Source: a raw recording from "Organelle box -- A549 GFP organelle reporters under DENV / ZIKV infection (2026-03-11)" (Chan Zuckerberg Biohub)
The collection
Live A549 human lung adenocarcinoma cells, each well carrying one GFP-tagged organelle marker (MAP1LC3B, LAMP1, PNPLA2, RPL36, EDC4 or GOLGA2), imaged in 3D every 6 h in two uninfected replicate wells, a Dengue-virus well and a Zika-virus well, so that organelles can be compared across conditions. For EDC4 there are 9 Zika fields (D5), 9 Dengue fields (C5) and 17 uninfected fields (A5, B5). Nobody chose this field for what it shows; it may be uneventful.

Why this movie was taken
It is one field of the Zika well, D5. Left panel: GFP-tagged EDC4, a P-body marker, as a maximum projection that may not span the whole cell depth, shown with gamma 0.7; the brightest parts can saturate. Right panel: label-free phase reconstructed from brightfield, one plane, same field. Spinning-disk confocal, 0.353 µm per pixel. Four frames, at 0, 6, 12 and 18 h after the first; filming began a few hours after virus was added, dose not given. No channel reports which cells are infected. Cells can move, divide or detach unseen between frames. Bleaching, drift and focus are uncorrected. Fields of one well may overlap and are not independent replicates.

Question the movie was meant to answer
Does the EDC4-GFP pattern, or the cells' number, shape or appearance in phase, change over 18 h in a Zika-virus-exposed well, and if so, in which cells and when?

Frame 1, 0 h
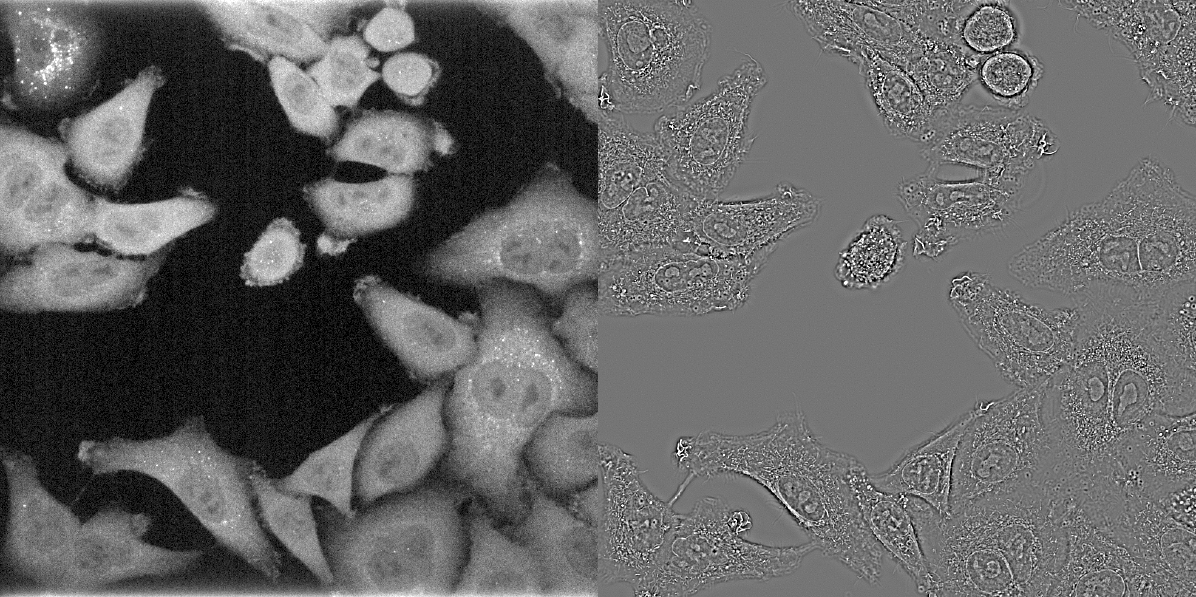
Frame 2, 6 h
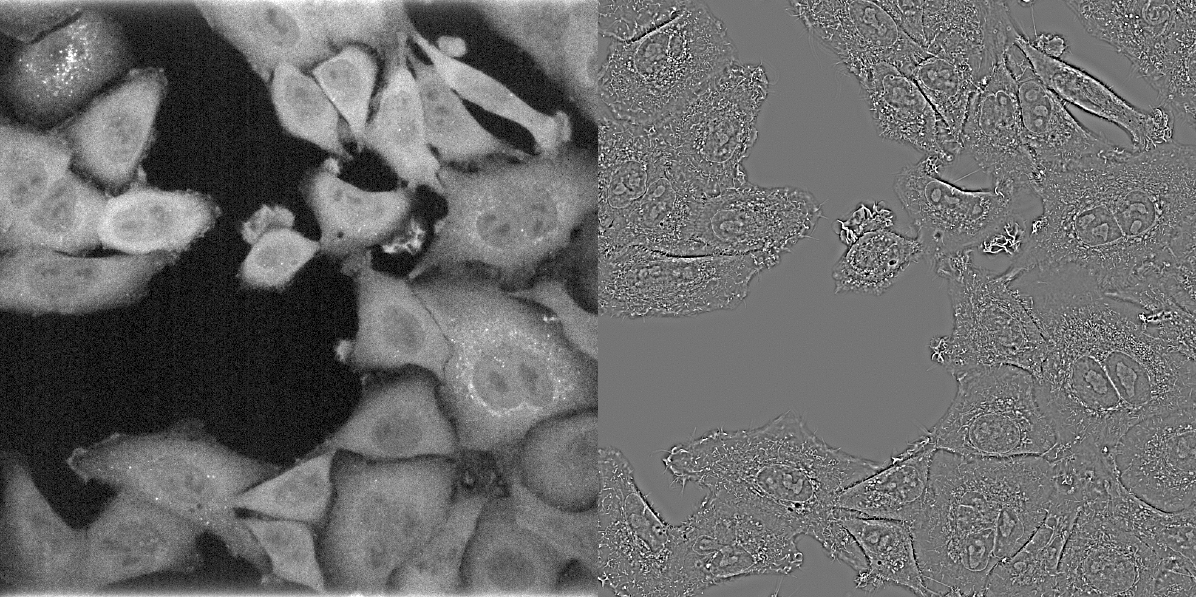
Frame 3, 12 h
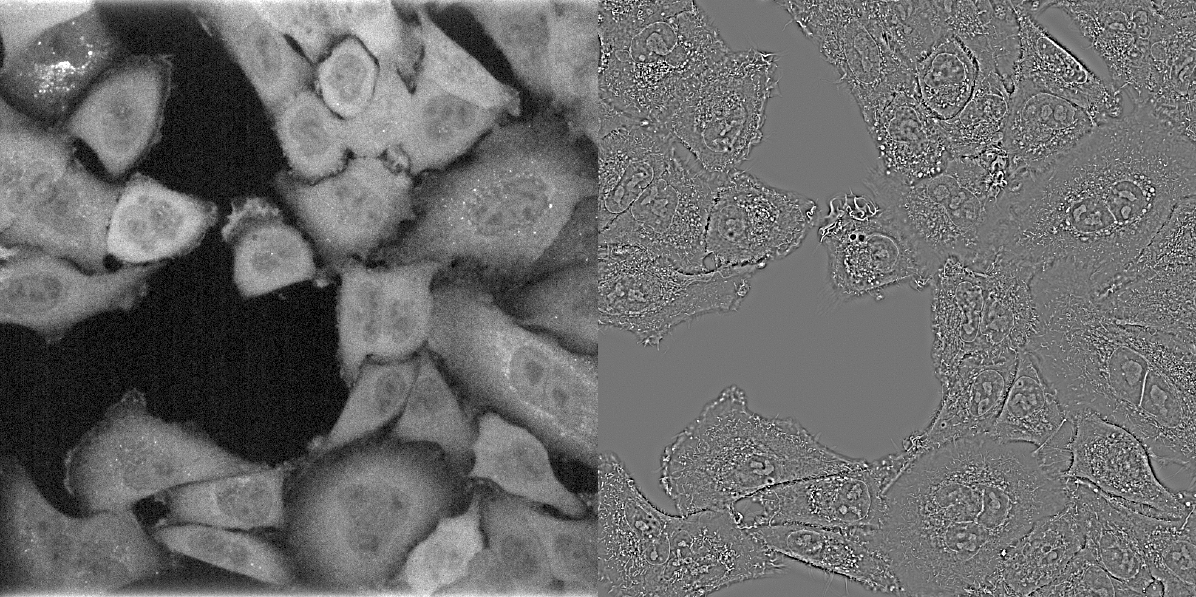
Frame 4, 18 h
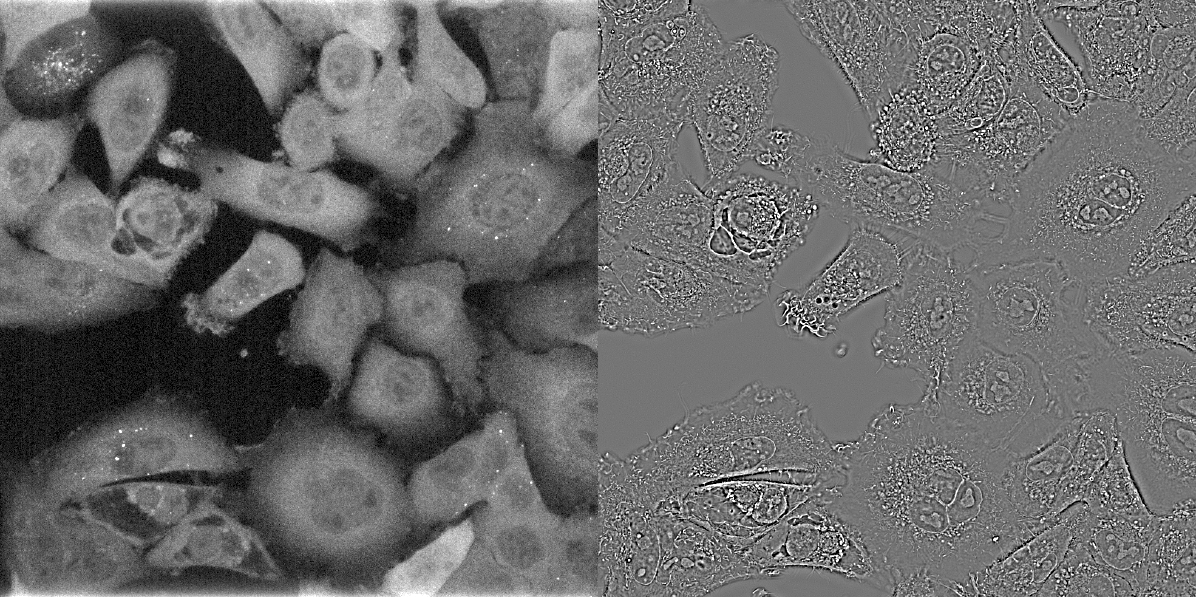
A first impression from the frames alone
Three cells develop large EDC4-poor cavities between 12 and 18 h. Seen: cells without such cavities at 12 h contain large, phase-outlined cavities at 18 h, with EDC4 confined to strands and patches around the nucleus. The cells stay attached and most neighbours look ordinary. The notes record similar cavities in a second Zika field, none clear in a third, and none in three uninfected fields. Known: Zika can cause ER-derived vacuolation and paraptosis-like death in other cells. Inference: a subset of cells may have reached a late stage of infection. Macropinosome or endolysosome swelling, or stress, would look alike.

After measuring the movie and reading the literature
Late cavities ring the nucleus in Zika-well cells
Between 12 and 18 hours of filming, three cells in one field of a Zika-exposed well filled with large fluid-like cavities near the nucleus; the same was clear in one of two other Zika fields and in none of three comparison fields, and it resembles Zika cell damage already described in other cell types, though infection was not tested.

Three tests that the infection claim needs could not be run: viral antigen, membrane markers and a second Zika well. What follows is therefore firm on appearance and open on cause.

The cavities are real in 3 of 3 named cells. At 12 h the cell at the free end of the left island is intact and bright; at 18 h it has several dim compartments, each outlined by a phase wall, around a compact nucleated body. Two small lower-left cells change likewise; identity across the gap is inferred from position and shape. Cavity GFP is 0.12-0.20, against 0.36-0.49 in nearby cell material and 0.044 in empty background.

Could the projection have made them? GFP is a maximum projection, so overlapping cells can create or fill dark areas, and partial floors are common in comparison fields too. The phase walls come from a single plane, which argues for true compartments. The exception is the largest cavity of the upper lower-left cell: a real hole lay close by at 12 h. Two probed spots in the lower cell also failed as clear cavities. No averaging was applied to the raw movie beyond its reduced size.

The pattern is clear in 2 of 3 Zika fields: here and in ZIKV_3, about six cells. ZIKV_8 has one small uncertain case. By unblinded eye it is absent in 0 of 3 positive comparison fields: one Dengue, two uninfected. A detector with cut-offs set after viewing found 13, 4 and 10 regions at 18 h in ZIKV_6, 8 and 3, against 1, 1 and 0. Most ZIKV_8 hits are false, and uninfected2_0 gave 2 and 3 at 0 and 6 h. A looser detector showed no difference between conditions. The count supports, but cannot replace, visual scoring.

Best explanation: late Zika vacuolation of a few cells, perhaps dilated ER. The nearest paper opened shows vacuoles in 217 of 247 virion-positive neural progenitors; others describe ER-derived vacuoles and paraptosis-like death. Swollen macropinosomes or endolysosomes would look the same, and a well effect remains possible with one Zika well.

What is left as new is small: the live A549 setting, the 12-18 h filming interval and, in two cells, cavities ringing the nucleus with a granular zone already present at 12 h. That zone was not scored in controls; calling it a replication region is a guess. No source paper was found, and the primary report could not be opened.

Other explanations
The probabilities overlap, since rival 1 may itself be Zika-driven.
1. Macropinosome or endolysosome swelling: 20-25%. For: large, clear, smooth compartments; ruffling cells nearby. Decided only by markers, which are absent. A549 can form macropinosome-derived vacuoles under a drug (PMC9267113, abstract only).
2. Well-specific stress unrelated to virus: about 20%. For: one Zika well. Against: absent in the three comparison fields, but those are in other wells, so they cannot exclude it.
3. Gaps between overlapping cells in the projection: about 5% for the left cell; perhaps 25% for the largest cavity of the upper lower-left cell, because a real hole lay close by at 12 h. Against: several walled compartments within one outline, also in the single-plane phase. A raised GFP floor alone does not exclude it.
4. Cell-in-cell (entosis): about 5%. For: the left cell's round nucleated body looks enclosed. Against: no second host nucleus is evident; the 12 h cell already held a nucleus plus granular zone; several ZIKV_3 cells have many small cavities.
5. Noise, focus or display artefact: under 2%; two channels agree.

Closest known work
Nearest opened: PMC9555206 (passages read): Zika-infected neural progenitors; 217 of 247 virion-positive cells (88%) had vacuoles. Same: intracellular vacuoles after Zika. Differs: other cell type, fixed electron microscopy, infection shown per cell. New here: only the live A549 setting, the 12-18 h filming interval and the layout round the nucleus.
PMC6971992 (opened, passages): review of ER-derived vacuolation, seen by time-lapse and electron microscopy; no A549 data in the passages read.
PMC7508361 (opened, passages): myoblasts; caspase-independent, paraptosis-like vacuolation at 48 h.
PMC5470047 (Monel 2017; tried, not in the open collection): primary report of massive vacuolization and paraptosis-like death with Zika. Known here only through citing papers; whether it covers A549 was not checked.
PMC7697661 (abstract only): vacuoles in infected neural progenitors.
PMC9267113 (abstract only): drug-induced macropinosome-type vacuoles in A549; different cause.
PMC11891074 (abstract only): cytoskeletal cages round viral factories; background to the geometry, not a test.

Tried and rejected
Looser detectors mixed cavities with nucleoli, gaps and thin margins. In a check the totals were similar across conditions, which does not support the claim; the a check printout was cut off before the Dengue and uninfected counts, so it gives no comparison. The stricter version finds the visible case but misses ZIKV_3 cavities and marks some nuclei and borders. Global shift estimates were inconsistent and unused. The 12 h values in a check are at fixed pixels while cells move, so they are not same-cell traces. P-body puncta were not scored. A search for Zika with EDC4/P-bodies gave no direct match. Not checked: remaining fields, LAMP1 and GOLGA2 wells (five-movie limit used).

